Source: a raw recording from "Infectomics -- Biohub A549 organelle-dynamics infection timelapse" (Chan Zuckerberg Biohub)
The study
The archive films live A549 human lung adenocarcinoma cells carrying fluorescent organelle reporters on Mantis, a combined label-free and light-sheet microscope, in uninfected, Zika virus and dengue virus conditions.

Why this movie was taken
It is one of many fields collected to follow organelle reporters over time in the three conditions; it was not picked for its content. Here dengue virus was added at MOI 5. Top panel: fluorescence, green = G3BP1, a cytosolic protein that can gather in stress granules. The archive lists a viral sensor (magenta), but this well shows only background in it, so the cells appear to lack it; no channel tells which cells are infected. Bottom panel: label-free phase of the same field, one plane. 44 frames, 27.6 min apart, from 4 h to 23.8 h after infection (taking the archive's hours post perturbation as the first frame); 0.183 µm per pixel. Fluorescence is a projection that may not span the whole cell depth, shown with gamma 0.7 and fixed contrast; the brightest parts can saturate. Bleaching, drift and focus are not corrected. Other fields of this well may overlap it. Uninfected and Zika fields were filmed in other wells.

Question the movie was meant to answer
How, if at all, do G3BP1 distribution and cell appearance change over these hours after dengue virus is added?

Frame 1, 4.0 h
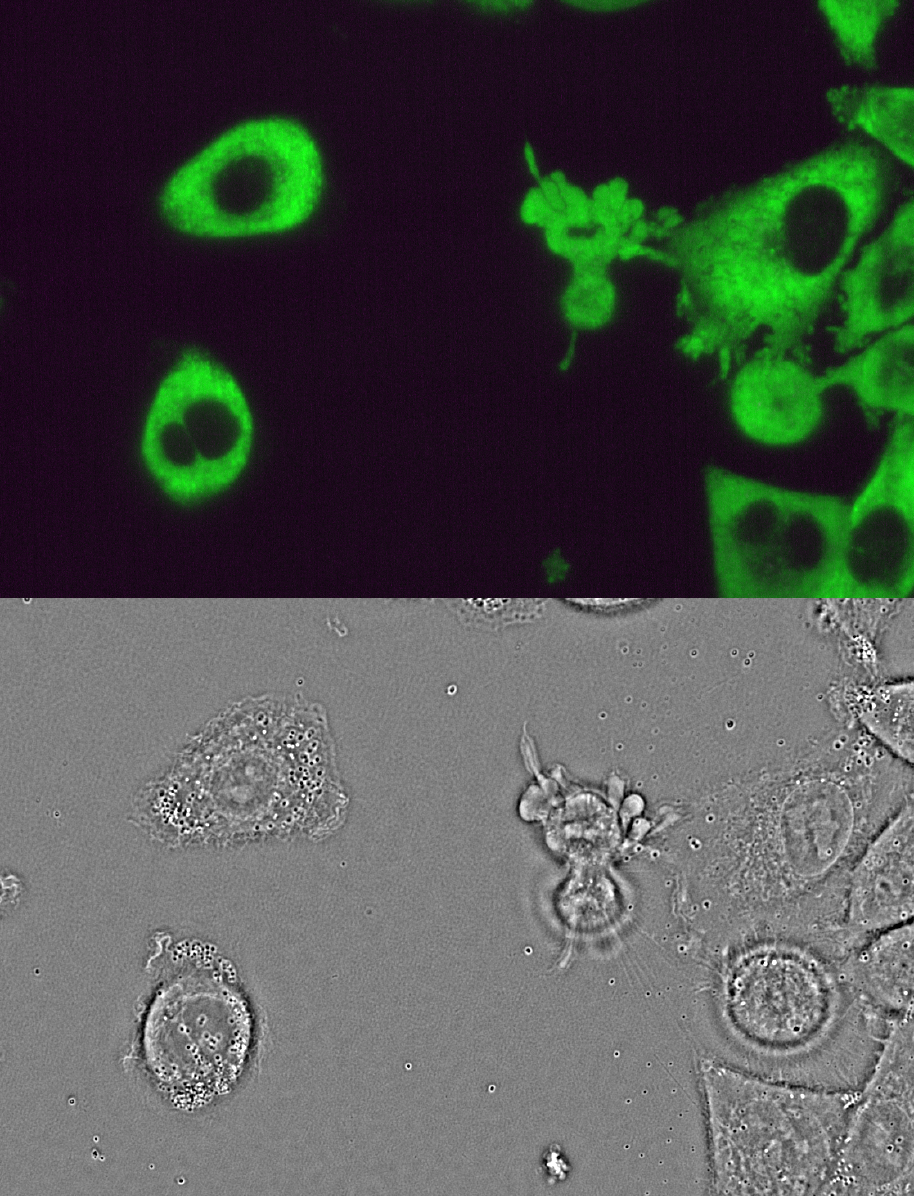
G3BP1 is dispersed through the cytosol of these A549 cells, the usual state of cells that are not condensing stress granules. It fills the cytoplasm, leaves the nuclei dark, and forms no distinct bright foci in any cell. G3BP1 binds RNA. When stress kinases such as PKR phosphorylate eIF2α and translation initiation stalls, mRNAs released from polysomes provide a scaffold on which G3BP1 condenses within minutes. Dengue could push either way: its double-stranded RNA can activate PKR, yet in other work flaviviruses often suppress granule assembly. The movie tests which outcome appears, if either. At 4 h, virus that has entered would probably still be uncoating or beginning translation and replication at the ER, and nothing here identifies infected cells.

The population is mixed. Two isolated cells carry many phase-dense vesicles or droplets, and one of them has two nuclear profiles, as does a cell in the cluster. A rounded cell beside the large spread cell has no clear nuclear void and is held by fine retraction fibres, so it is probably mitotic. Nearby, an hourglass-shaped cell blebs heavily; the dark bar in its upper lobe may be condensed chromatin, suggesting late division with a cleavage furrow, although apoptotic blebbing is not excluded. Later frames should decide.

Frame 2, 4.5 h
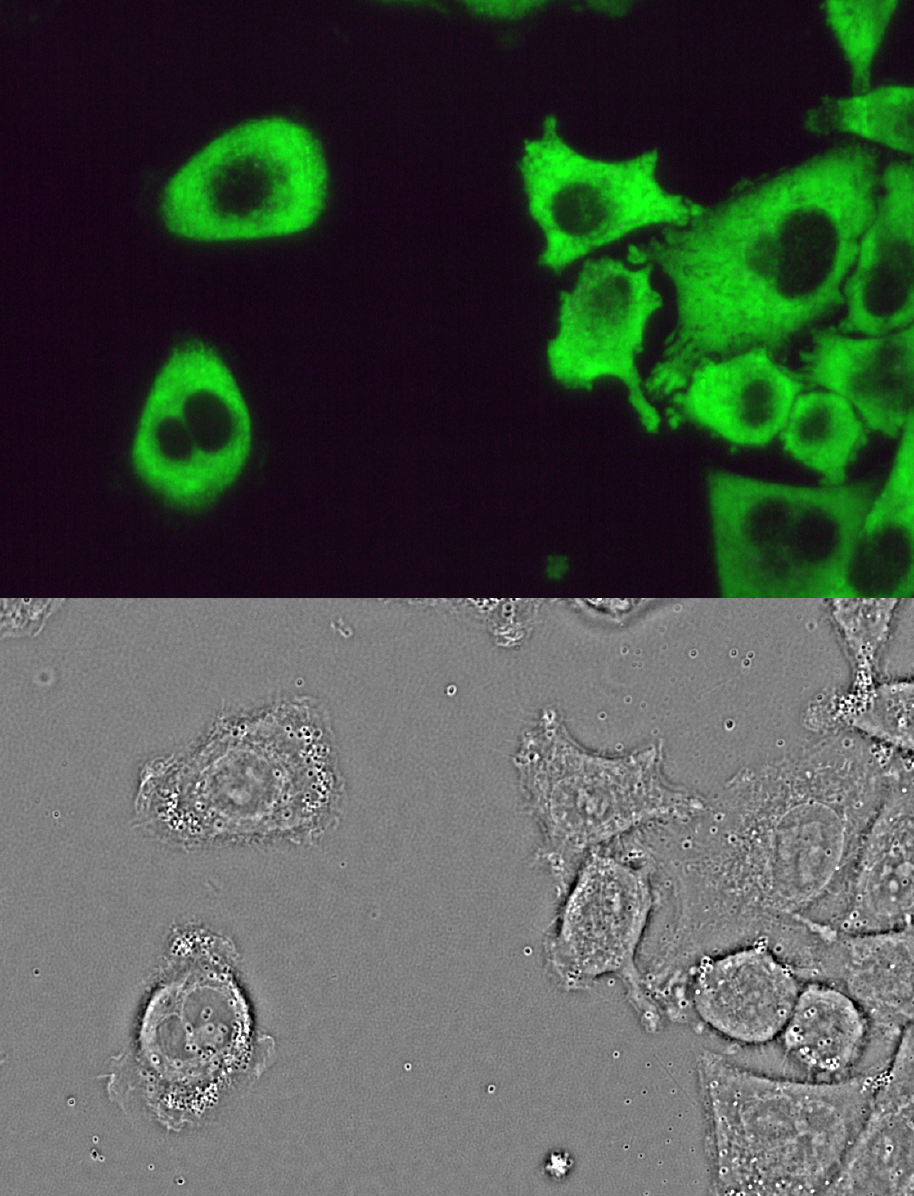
Two cells have completed division, which settles the earlier uncertainty. The hourglass cell was in cytokinesis, not apoptosis: its lobes are now two spreading daughters, and the blebs are gone. Blebbing late in division is usual when actomyosin contraction raises cortical tension and pressure. As that contraction relaxes, the daughters probably rebuild adhesions, which fits their flattened bodies and pointed extensions.

The rounded neighbour was indeed mitotic. Within one interval it has become two touching daughters, still thick and compact in phase, so it probably passed through anaphase and furrowing between frames.

The daughters again show G3BP1-poor nuclei, most clearly in the upper spreading cell, as expected once nuclear envelopes reform and exclude this cytosolic protein. Their nuclei look less dark than the large neighbour's, perhaps because more cytoplasm overlaps them in the projection.

G3BP1 remains dispersed, without distinct foci in dividing or interphase cells. So far there is no visible stress-granule response, and these divisions do not reveal who is infected.

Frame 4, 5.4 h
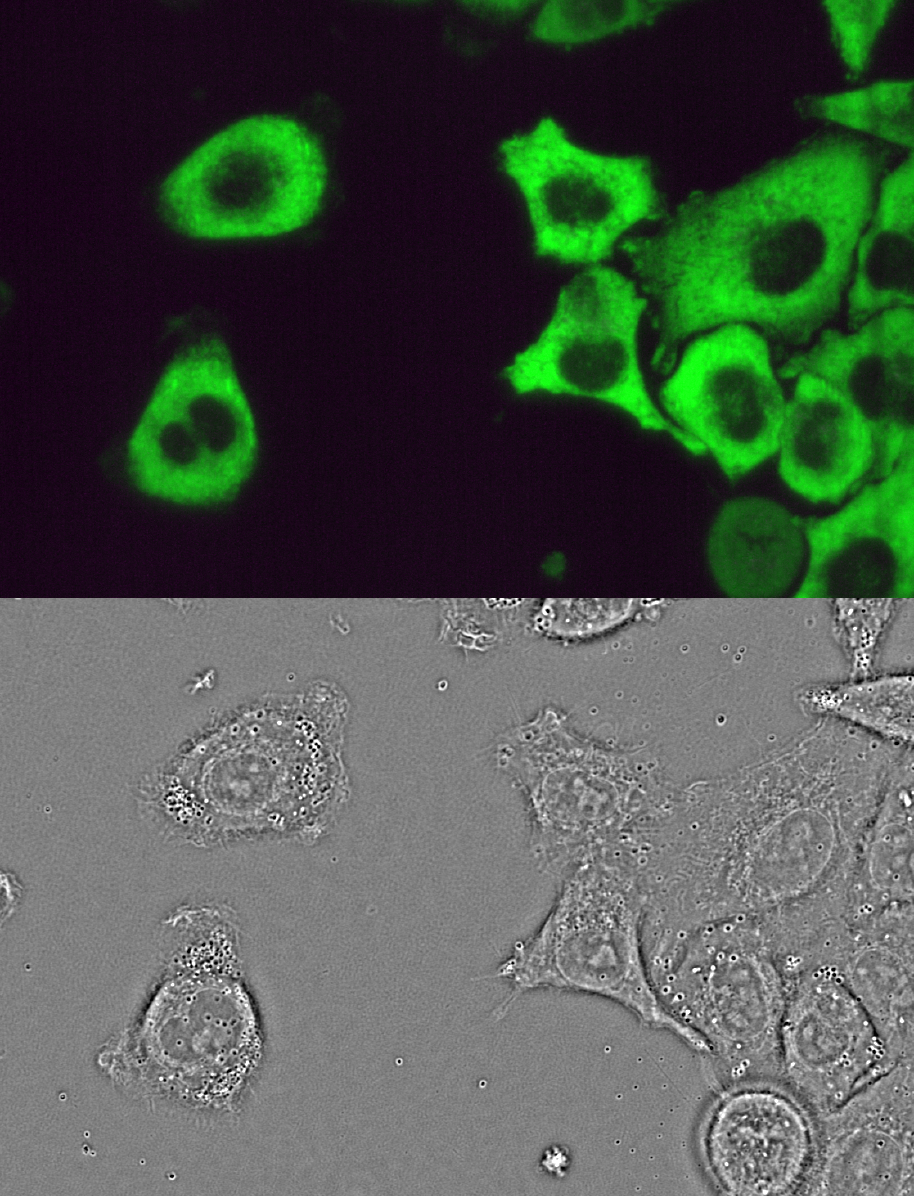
The binucleate-looking cell below the cluster has entered mitosis. It was still flat and angular with two nuclear profiles at 4.9 h; by 5.4 h it is a sphere with a bright phase rim. G3BP1 now occupies the former nuclear area except for a faint, irregular dark figure, probably condensed chromosomes. Nuclear envelope breakdown would let this cytosolic protein in, while dense chromatin still excludes it. If the cell was truly binucleate, both chromosome sets may now share one cytoplasm, risking a multipolar spindle. Its dimness is not new, so it probably reflects lower reporter expression rather than G3BP1 loss.

The four recent daughters are returning to interphase. The later-born pair has flattened and its nuclei have enlarged, as expected when chromatin decondenses and nuclear import resumes. The lower daughter of the earlier pair has pulled into a triangle with a long process along its neighbour.

G3BP1 still forms no distinct foci, and continued cycling does not show who is infected.

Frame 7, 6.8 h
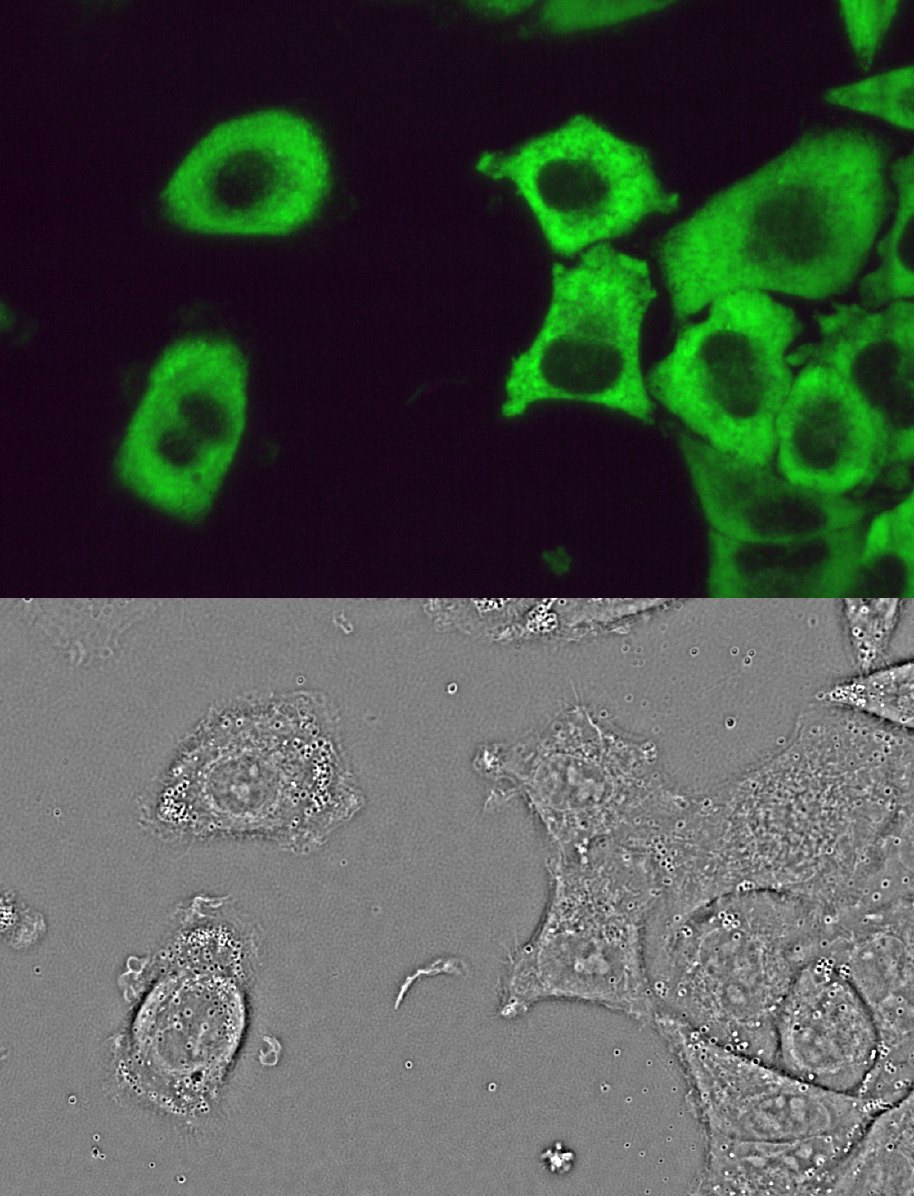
The dim mitotic cell has finished dividing: it was still round at 5.4 h, but by 5.8 h two touching daughters had formed and begun to spread, and they are now flat and polygonal. Both again exclude G3BP1 from their nuclei, so their envelopes have reformed, and both inherited the mother's low reporter level. Only two daughters are visible, which gives no support to the multipolar division I raised, although the lower one is cut by the field edge.

The lower daughter of the earlier pair has shortened its long process and broadened, probably through continued adhesion remodelling.

The large spread cell has lost its ragged fringe, and its nucleus has become indistinct in both G3BP1 and phase at 6.8 h. It may be thickening toward mitosis, but more overlying cytoplasm or a focus shift could look similar.

G3BP1 remains without persistent granule-like foci, so there is still no visible stress-granule response; infection status remains unknown.

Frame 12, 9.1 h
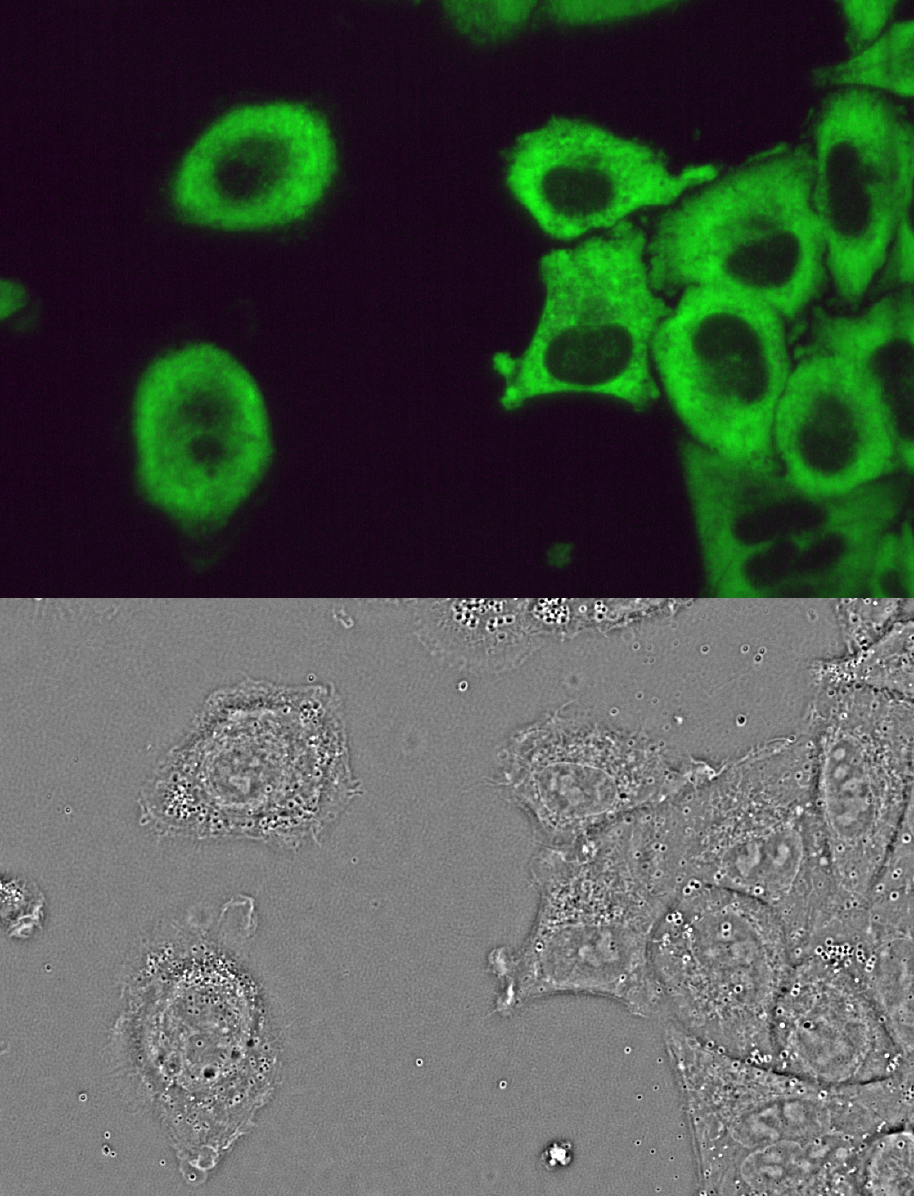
The large spread cell was indeed entering mitosis, and it has now divided. By 7.2 h it was a dumbbell of two heavily blebbing lobes, with a G3BP1-poor bar in one that is probably condensed chromatin. By 7.7 h two flattened daughters had G3BP1-poor nuclei, so their envelopes had reformed. Going from a flat cell to cytokinesis in one 28-min interval suggests that it was already in late prophase or at envelope breakdown at 6.8 h. G3BP1 looked dimmer during division but recovered in the daughters, which fits a rounded cell extending beyond the imaged depth better than protein loss.

The isolated cell with two nuclear profiles gained phase-dark bodies by 7.2 h, some matching small G3BP1 voids. They are probably vacuoles or droplets that exclude cytosol, and they do not identify infection. Its ruffles kept changing position.

G3BP1 is finely mottled in the lower daughter of the first pair, as before, with no clear granules, so the cells still show no stress-granule response at 9.1 h.

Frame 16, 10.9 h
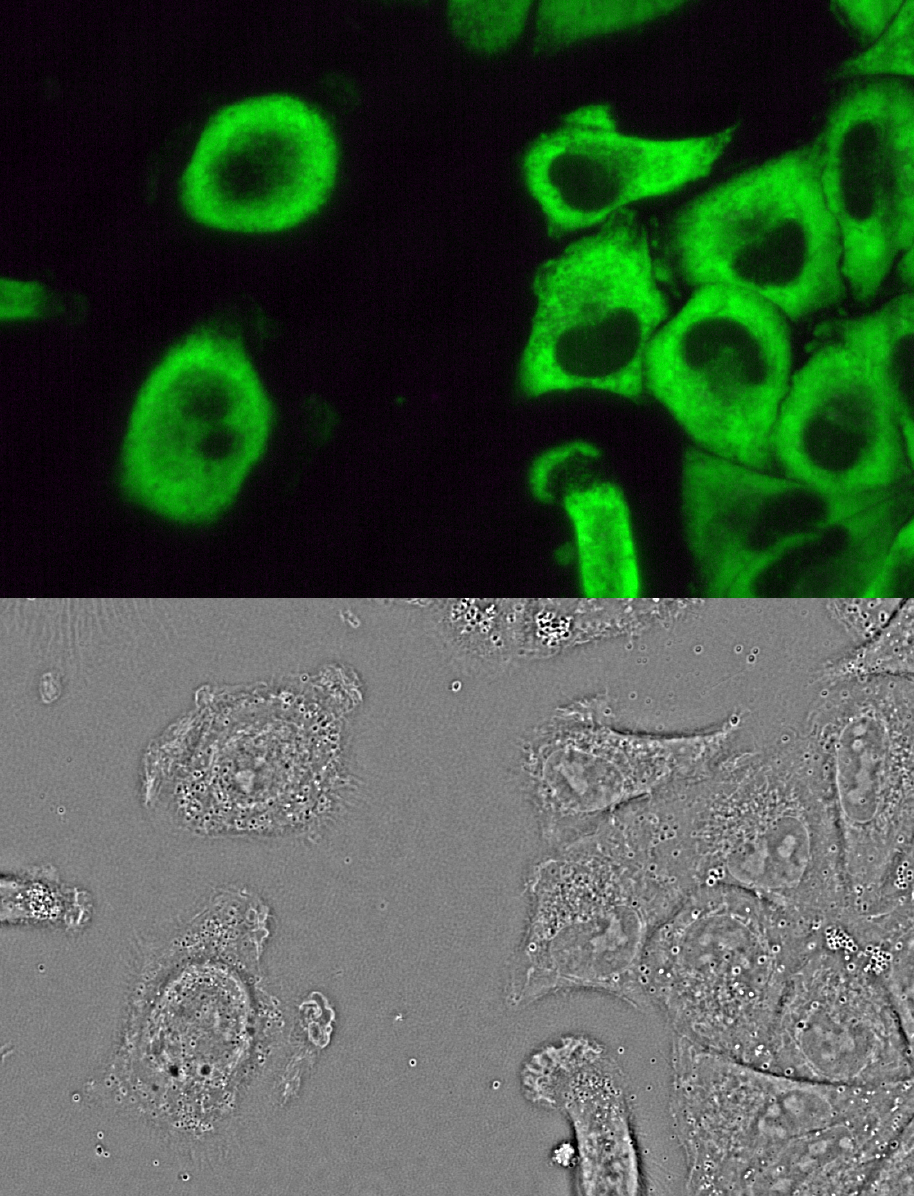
Migration and shape change dominate this interval, while G3BP1 still shows no stress-granule response. A cell crawls into view below the cluster: only its curved front is visible at 10.4 h, but by 10.9 h it has advanced about one nuclear length, with a ruffled front and narrow body. Such a shape usually reflects actin-driven protrusion ahead of a contractile rear. Behind its G3BP1-bright rim lies a G3BP1-poor zone, probably thin or crowded with vesicles that exclude cytosol.

The upper daughter of the first pair polarises into a tapered cell, while its sister withdraws its outer protrusions, so both are still remodelling adhesions. The lower isolated cell keeps moving its ruffles; its largest phase-dark body, prominent at 9.5 h, is smaller by 10.4 h, consistent with a dynamic vacuole.

One cluster cell's nuclear void becomes crescent-shaped, from either nuclear indentation or overlying cytoplasm. Slight brightening across the cluster, as sensor background drops, may be an imaging change. None of this identifies infection.

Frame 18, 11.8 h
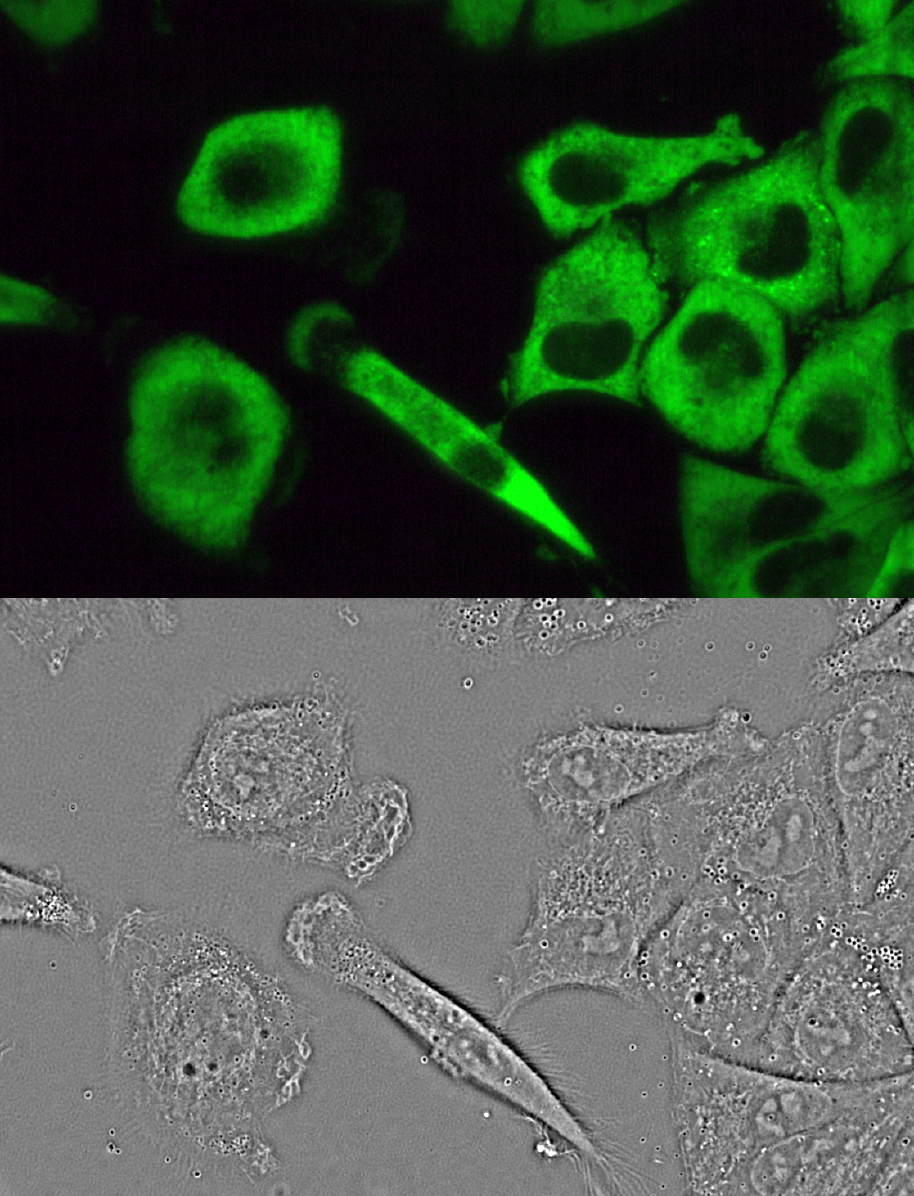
One cluster cell now forms the first distinct G3BP1 foci of the movie. Small bright puncta gather beside its nucleus and through the nearby cytoplasm at 11.8 h. They were absent at 11.4 h, and its neighbours remain diffuse or mottled. This fits early stress-granule assembly: stalled initiation frees mRNA on which G3BP1 condenses, and the process can finish within one interval. Dengue RNA sensed by PKR is a possible trigger, but so is another stress, and nothing shows that this cell is infected. The cell stays flat with an intact nucleus, so it is not visibly dying. Later frames must show whether the foci persist.

The migrating cell crosses into the open space, its front covering about 50 µm in 55 min. Its nucleus sits toward the rear, and the tapering tail leaves retraction fibres, consistent with front protrusion coupled to rear contraction. G3BP1 is brightest in that tail without granules, probably because the cytoplasm there is thicker.

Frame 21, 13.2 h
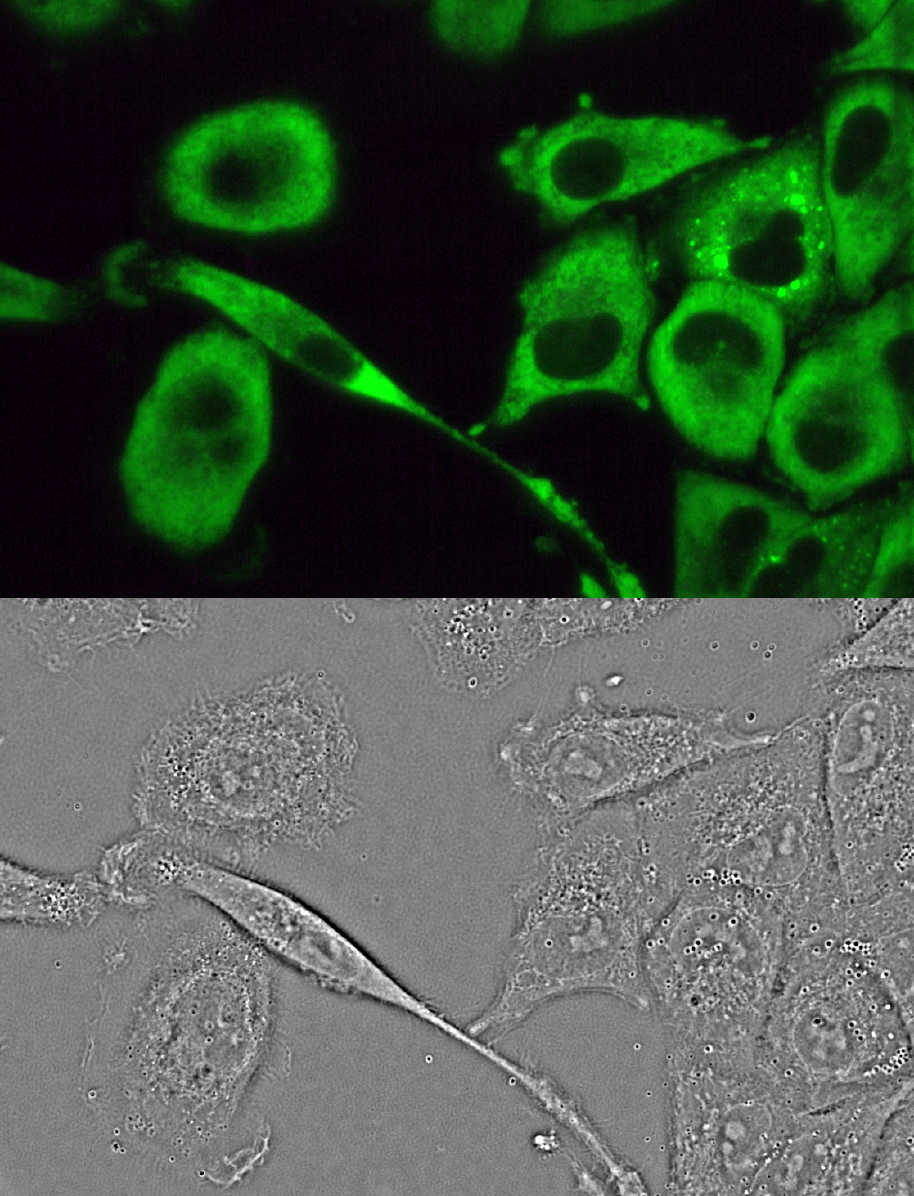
Stress-granule-like condensates in the cluster cell persist and coarsen. The fine puncta seen at 11.8 h become larger by 12.7 h, and by 13.2 h the largest are rounded and sit against the nucleus. The cytosol between them looks dimmer, as expected if dispersed G3BP1 is being recruited. Growth and fusion of liquid-like granules would explain the change, although 28-min sampling could miss cycles of dissolution and reassembly.

A second cell now responds: one of the dim daughters born near 5.8 h, apparently the lower, forms puncta beside its nucleus at 13.2 h, having been diffuse at 12.7 h. Most neighbours remain diffuse. Such cell-by-cell onset would fit asynchronous sensing of viral RNA by PKR, but no marker shows that either cell is infected.

The migrating cell's nucleus advances about 30 µm, while its rear stays attached and is drawn into a long, beaded tether. Protrusion and body movement are therefore probably outpacing rear detachment.

